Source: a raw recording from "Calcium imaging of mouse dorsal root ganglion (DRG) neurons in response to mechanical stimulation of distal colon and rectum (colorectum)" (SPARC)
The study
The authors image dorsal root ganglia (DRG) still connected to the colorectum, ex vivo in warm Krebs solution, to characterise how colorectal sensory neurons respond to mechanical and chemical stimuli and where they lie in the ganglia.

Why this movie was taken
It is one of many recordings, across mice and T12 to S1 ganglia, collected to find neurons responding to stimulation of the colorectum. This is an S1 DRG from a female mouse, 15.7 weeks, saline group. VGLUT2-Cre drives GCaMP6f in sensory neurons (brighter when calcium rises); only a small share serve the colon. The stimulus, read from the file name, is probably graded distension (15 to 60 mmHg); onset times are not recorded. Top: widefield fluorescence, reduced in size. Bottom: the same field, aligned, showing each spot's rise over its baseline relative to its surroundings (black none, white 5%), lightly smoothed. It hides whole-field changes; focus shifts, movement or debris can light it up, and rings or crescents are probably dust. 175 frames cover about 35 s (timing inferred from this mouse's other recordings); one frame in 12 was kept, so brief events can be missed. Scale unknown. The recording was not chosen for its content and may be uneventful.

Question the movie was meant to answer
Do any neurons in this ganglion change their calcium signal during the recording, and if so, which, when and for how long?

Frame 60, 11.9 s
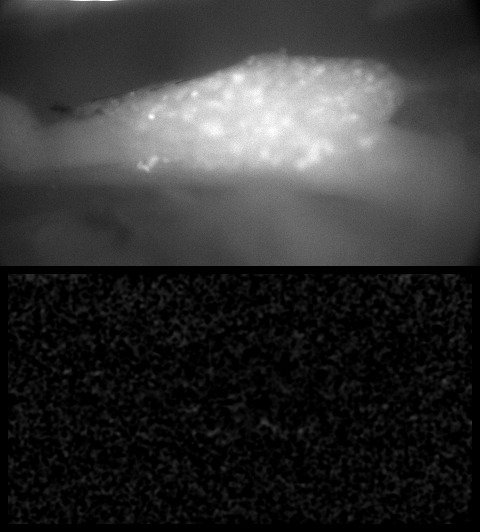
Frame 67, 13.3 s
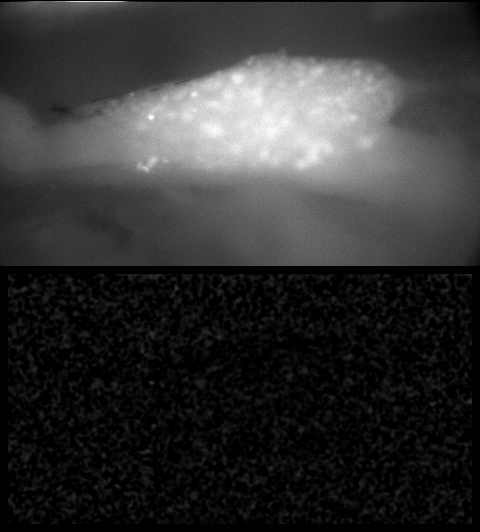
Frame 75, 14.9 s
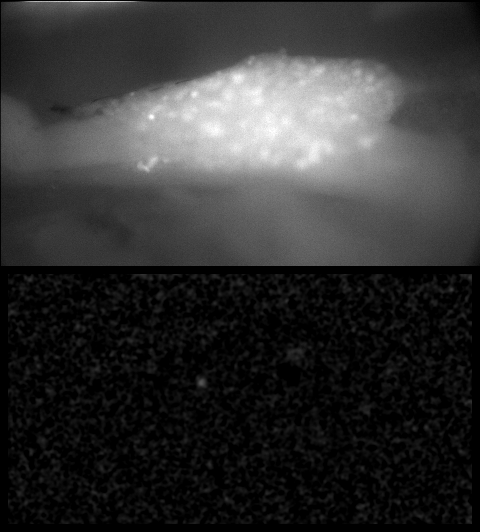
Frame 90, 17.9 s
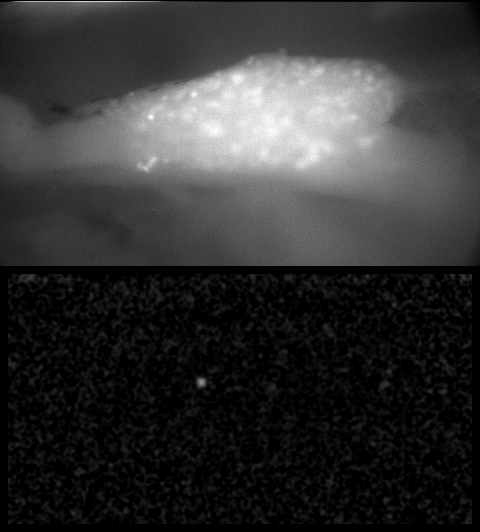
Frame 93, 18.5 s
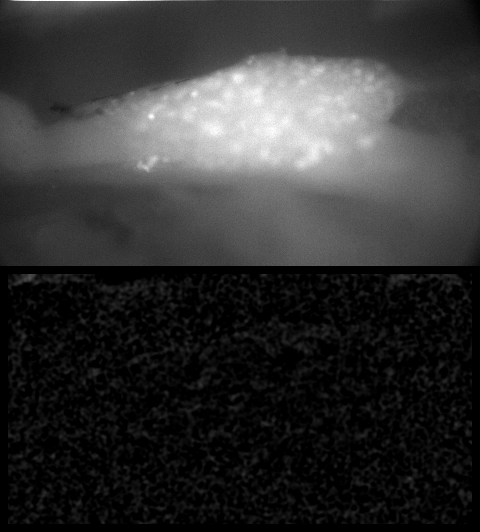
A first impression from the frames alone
The calcium response grows over three displacements, then largely fails at the largest one. Seen: this soma brightens within all four displacements. It is faint in the first, stronger in the second and strongest in the third (about 3% above its surroundings near 24 s). In the fourth and largest it gives only a brief onset burst at 26.4-27.2 s and weak flickers at 29-31 s. Known: low-threshold distension afferents usually fire at least as much at higher pressure. Inference: the ending may adapt over the series, the fibre may enter depolarisation block, or spikes may fail to invade the soma at the axon's branch point. A response that peaks at intermediate stretch would be an unusual code. The onset burst shows that the soma could still be detected early in the fourth step, so gross loss of focus from the start is unlikely. My earlier comparison with a second recording of this ganglion found the same order. One artefact remains: a dust arc emerges beside the soma in the fourth step and could raise the local surround that is subtracted.

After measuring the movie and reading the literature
One gut neuron falters at the largest stretch
In both distension recordings of one mouse ganglion, the same gut-sensing neuron answered three stretches of the bowel more and more strongly, then gave little more than a short burst at the fourth and largest; why is untested.

What cannot be tested comes first. There is no pressure log, the largest stretch always came last, and there is no axon recording. The cause of the failure, and whether it depends on stretch strength or on stimulus history, is therefore untested. The count is one neuron in one mouse, in two of two distension recordings.

What is seen is solid enough to keep. In the top-panel fluorescence the neuron rises by 0.35, 1.56, 2.08 and 1.02% over four displacements. In the second recording, at another focal plane, it rises by 0.94, 2.56, 2.87 and 0.64%. The steps were dated from the moving border of the already registered stack. No other position in the ganglion drops as much from the third to the fourth step in either recording.

Several measurements count against the reading. In the main movie sharpness falls by 4.8% in the fourth step, although blurring the data equally changes almost nothing. Errors from movement and dust are largest in that step, and a dust offset of about 0.34 points cannot be ruled out. After removing any constant offset the drop in the main movie is small, 0.71 to 0.58, but it remains 0.95 to 0.36 in the second. The second recording, with no sharpness loss, therefore carries most of the weight. Both share the same dust, so they are not fully independent on that point.

Could processing have made it? The processed panel alone could not be trusted, because it subtracts surroundings and smooths. The order survives in raw and differently normalised traces. Keeping one frame in 12 can hide brief events but should not remove a sustained signal lasting seconds.

In two other mice, 0 of 5 spots chosen on the third step alone fall in the fourth. Without registration six of seven in one ganglion seemed to fall, which shows how easily movement imitates this effect. Another mouse's cell answers the first step more than the second, so uneven responses need no special mechanism.

The fourth step starts with a burst within about 0.2 s, followed by near silence. This hints that the ending was still driven and that its output then failed. But late flickers return, and local wall mechanics or chance variation remain live rivals.

The nearest paper I opened, on the same preparation with 791 neurons, sorts cells by threshold and does not describe a falling response in the passages read. What is left as new is one repeatable case. It deserves a randomised-order test, not yet a claim about how the bowel's sensory nerves code stretch.

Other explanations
1. Local wall mechanics or movement of the gut changing the load on this ending (about 0.35 together with chance variation between steps). For: signals fluctuate within steps; in 20200624 S1 a cell answers step 1 (0.76%) more than step 2 (0.18%) and then rises to 4.33 and 6.5% (trace), so uneven step order occurs without any failure at the top. Against: prompt burst in step 4.
2. Fatigue over four steps instead of stretch strength: inside the 0.5 above, not separable.
3. Focus loss (about 0.04). For: sharpness -4.8% in lyr2_2. Against: no sharpness loss in lyr1_2, where the drop is larger, and the blur control. A local depth change is not excluded.
4. Dust or background subtraction (about 0.06). For: both recordings share the dust pattern and the large fourth shift, so the repeat does not exclude it, and quiet-window error is 0.34. Against: same order raw and with three references; no ganglion position shows as large a drop.
5. Fourth pressure not delivered (about 0.05). Against: largest border shift in both. A second spot (row 116, column 386) rises most in step 4 (1.55, 0.82%), but in lyr1_2 it was not among the spots passing the step-3 test and lies near the ganglion edge.

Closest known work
Nearest opened: PMC6513768, same ex vivo preparation and graded distension, 791 neurons sorted by threshold. Same: cells responding at all four pressures. Left as new: one cell whose signal falls at the fourth step, in two recordings. It also warns that GCaMP size is a weaker measure than spike counts across cells (within-cell comparison is used here). It reports no muscular-mucosal cells in S1; this S1 cell is active in distension and shear movies, but shear onset is not logged, so that is a lead only.
PMC13254814 (opened, passages): bladder afferents that plateau, and a rare constantly firing class inhibited by noxious stimuli. Differs: other organ; our cell is near silent before the steps and excited by smaller ones.
PMC7991386 (opened): see source paper.
PMC3791392 (opened, passages): calcium in colonic afferent endings under stretch; the passages returned do not address loss at high stretch.
PMC4686302, PMC9847955 (not opened; abstracts): spike filtering at the axon branch point, a possible mechanism, not tested here.

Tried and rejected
Cross-correlation registration was unstable, replaced by gradient registration. No full dust map: the soma's activity confounds it. One simultaneous two-camera recording: rejected, step times differ by 3-4 frames and dust is shared. Radial-spread comparison: unusable in step 4, its baseline held decaying step-3 signal; in lyr1_2 it even came out negative (-1.37%). My first comparison with other mice picked spots by peak brightness, which favours step 4; replaced by selection on step 3. In a check unregistered data gave falling L2 spots and border spots in 20200624. The L2 layout was first misread. A check failed on syntax and was rerun. Ten searches found no matching colorectal result; they match titles and abstracts only.

